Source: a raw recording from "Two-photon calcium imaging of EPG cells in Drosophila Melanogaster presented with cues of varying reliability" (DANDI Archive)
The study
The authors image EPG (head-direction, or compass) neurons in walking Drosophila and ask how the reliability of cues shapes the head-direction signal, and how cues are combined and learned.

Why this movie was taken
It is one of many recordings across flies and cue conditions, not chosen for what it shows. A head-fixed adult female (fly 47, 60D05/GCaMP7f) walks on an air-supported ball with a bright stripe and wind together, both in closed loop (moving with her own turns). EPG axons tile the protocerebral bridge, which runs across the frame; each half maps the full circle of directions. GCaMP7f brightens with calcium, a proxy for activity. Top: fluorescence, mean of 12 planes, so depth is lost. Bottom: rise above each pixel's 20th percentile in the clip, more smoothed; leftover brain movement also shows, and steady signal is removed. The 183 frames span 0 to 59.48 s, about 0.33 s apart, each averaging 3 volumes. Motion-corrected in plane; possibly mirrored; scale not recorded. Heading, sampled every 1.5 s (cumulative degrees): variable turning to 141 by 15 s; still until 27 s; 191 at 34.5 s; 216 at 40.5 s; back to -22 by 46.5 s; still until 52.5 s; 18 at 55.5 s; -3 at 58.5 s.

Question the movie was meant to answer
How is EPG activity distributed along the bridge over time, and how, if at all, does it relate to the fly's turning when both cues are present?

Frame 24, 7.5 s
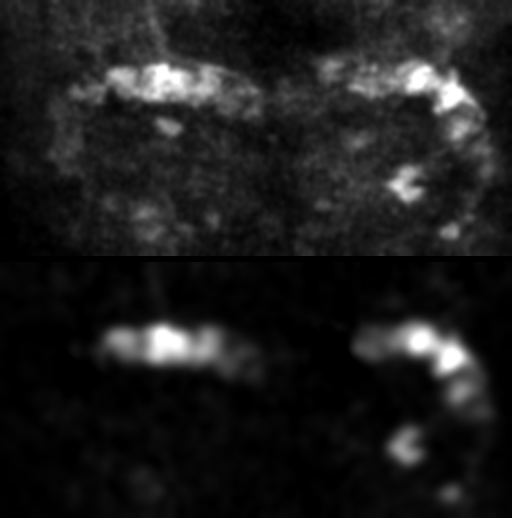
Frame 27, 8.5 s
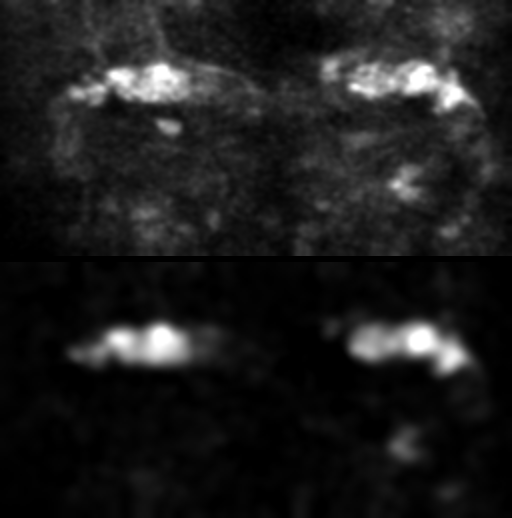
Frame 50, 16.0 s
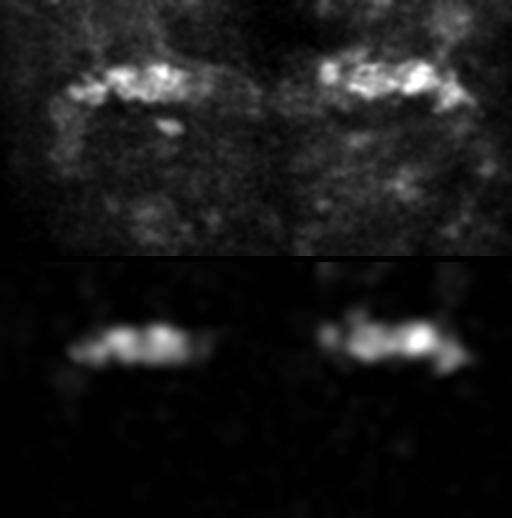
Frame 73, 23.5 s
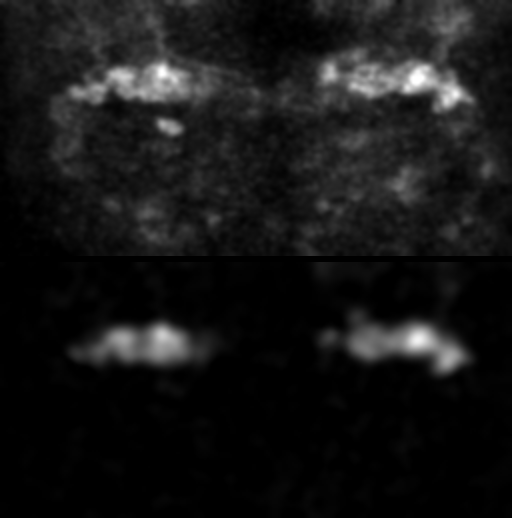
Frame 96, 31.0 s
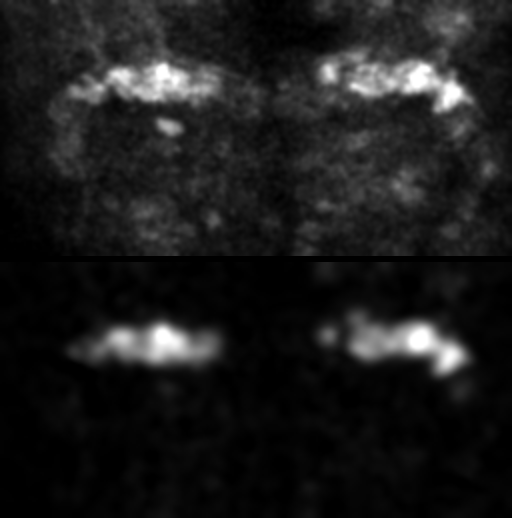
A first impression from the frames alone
Compressed heading map: about 85 degrees of heading occupy under one glomerulus of bump movement. In the frames, the mid-bridge groups stay active from 8.5 to 42.5 s with only small leans, while the supplied heading runs from about 130 to 216 degrees. Elsewhere, the 21-degree fall from 18 to -3 visibly shifts the bump at the map's edge, so gain differs between directions. Headings near 130 gave the same place at 9 and 31.5 s, and the starting pattern returned near -3. Both argue for a fixed, uneven map over drift (inference). Learned ring-neuron synapses or cue anchoring could compress some directions. One pass through each heading is thin evidence.

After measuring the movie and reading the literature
One-minute compass mismatch: drift or uneven map unresolved
In one fly's brain compass, activity moved only about half as far as the fly turned over part of one minute, and this short clip cannot tell a fixed uneven map from a compass that slipped for a while and recovered.

Compass (EPG) neurons carry one activity bump in each half of the bridge, expected to move one glomerulus per 45 degrees of turning. The first reader saw little movement while heading ranged from about 130 to 216 and proposed a permanently compressed map.

The decisive test, repeat visits to held headings over many rotations with full-rate yaw and cue position, cannot be run: no held heading recurs in this minute, and the only other movie from this fly is unusable. The interpretation therefore stays open.

What is seen: between one pair of still epochs, headings 142 and 189, the bump moved 9-10 degrees for 48, in 8 of 8 decoder variants. From 132 to 216 it moved about 40-44 degrees (34-58 with jittered glomerulus angles and weights), about one glomerulus rather than clearly under one, where 1.9 was expected. The zone is not frozen: the bump followed the 163-132-173 swing at near-unity gain, and stalled mainly at 173-191. The stretch from 83 to 142 is expanded (gain 1.7-2.0).

Two readings remain. In one, the offset between bump and heading changed in time: an excess appeared around the fast turn at 6-9 s and was gone after 32-34 s. Some revisits differ by 14-24 degrees, and a kernel comparison over 21 heading events mildly favours drift (15.0-15.7 against 16.3-17.8 degrees error). In the other, the map is fixed but uneven: a monotone map predicts about as well as cubic drift, some revisits agree to 4-5 degrees, and after 16.5 s the still bump barely drifted. My earlier cubic test favouring drift is withdrawn: it chose drift in every simulation, even with a true fixed map. I put time-varying offset at about 50% and a fixed uneven map at about 30% (an upper bound on the novel case, which also needs reproducibility). Causes, including learned synapses, are untested.

Could the processing make it? Averaging 12 planes merges depth, and averaging three volumes blurs fast turns, but neither should hide a shift between still epochs (inference). Unequal glomeruli can distort gain to 0.72-1.59, not 0.2. Excerpting matters most: a clip chosen for much turning still gives one or two passes through each heading, which makes drift and a fixed map look alike. Heading sampled every 1.5 s adds timing error.

Of four other testable movies, two had any 86-degree window with slope below 0.4, both with large offset wander; the best-tracked two-cue fly had 0 of 13.

The source paper reports offset variance, not gain by direction. The nearest test, in darkness, found bump velocity consistent across orientations. Offset drift itself is known.

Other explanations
1) Fixed uneven map (compressed about 160-190, expanded 83-142), about 30%. FOR: gain 0.2 in 8 of 8 decoder variants; 9 and 31.5 s agree to 4-5 deg; an isotonic or kernel map predicts held-out events better than a constant offset (16-18 vs 22-27 deg, lag 0.3 s). AGAINST: near-unity gain in the 163-132-173 swing, differing revisits, kernel test mildly favours drift. Learned synapses as its cause: untested.
2) Poor anchoring with the stripe behind the fly, about 10%. A related study excludes cue positions 150-210 deg; absolute cue position not supplied.
3) Decoder or optics, about 5% as full cause. Unequal glomeruli alone can give local gain 0.72-1.59, not 0.2; both halves agree.
4) Discrete attractor sticking, low: bump mobile inside the zone; a published test in darkness found no such signature.
5) Ball slip or 1.5-s sampling, about 5%: would need about 38 deg of yaw error near 31-34 s; cannot be checked.

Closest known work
Nearest: PMC11537979 (opened passages): bump velocity by orientation in walking flies, consistent across orientations in several flies, in darkness. Different: here stripe and wind are on, and one minute of one fly. Left as new: only a possible direction-specific compression with cues, not established.
PMC12321575 (opened): same data; offset variance, no gain by direction.
PMC5440168 (opened passages): EPG bump tracks turns in darkness with drift and 'larger, low frequency shifts'.
PMC9729112 (opened passages): excludes cues behind the fly; says continuous learning would leave the map 'progressively skewed'; a possible mechanism, not this measurement.
PMC11349202 (opened passages): model with unevenly placed ring-neuron fields.
PMC10060160 (opened passages): mouse drift and reset; 'gain' there means activity level.
PMC9286743, PMC12724720, PMC11065082: search hits, not opened.

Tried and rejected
Cubic fixed map vs cubic drift: withdrawn, because calibration showed it always favours drift. 'Drift while still is twice the shift': withdrawn, since most is settling before 16.5 s. Lag scan does not remove the mismatch. Decoder heterogeneity rejected as full cause. Same-fly stripe-only movie unusable. Multi-turn wind movie: full turns are followed, so the decoder can see unity-like movement. Not possible here: many rotations, full-rate yaw, cue position, repeat held visits. Searches 12, 13, 21-23, 27, 28, 31, 32 found no report of direction-specific compression in this system.

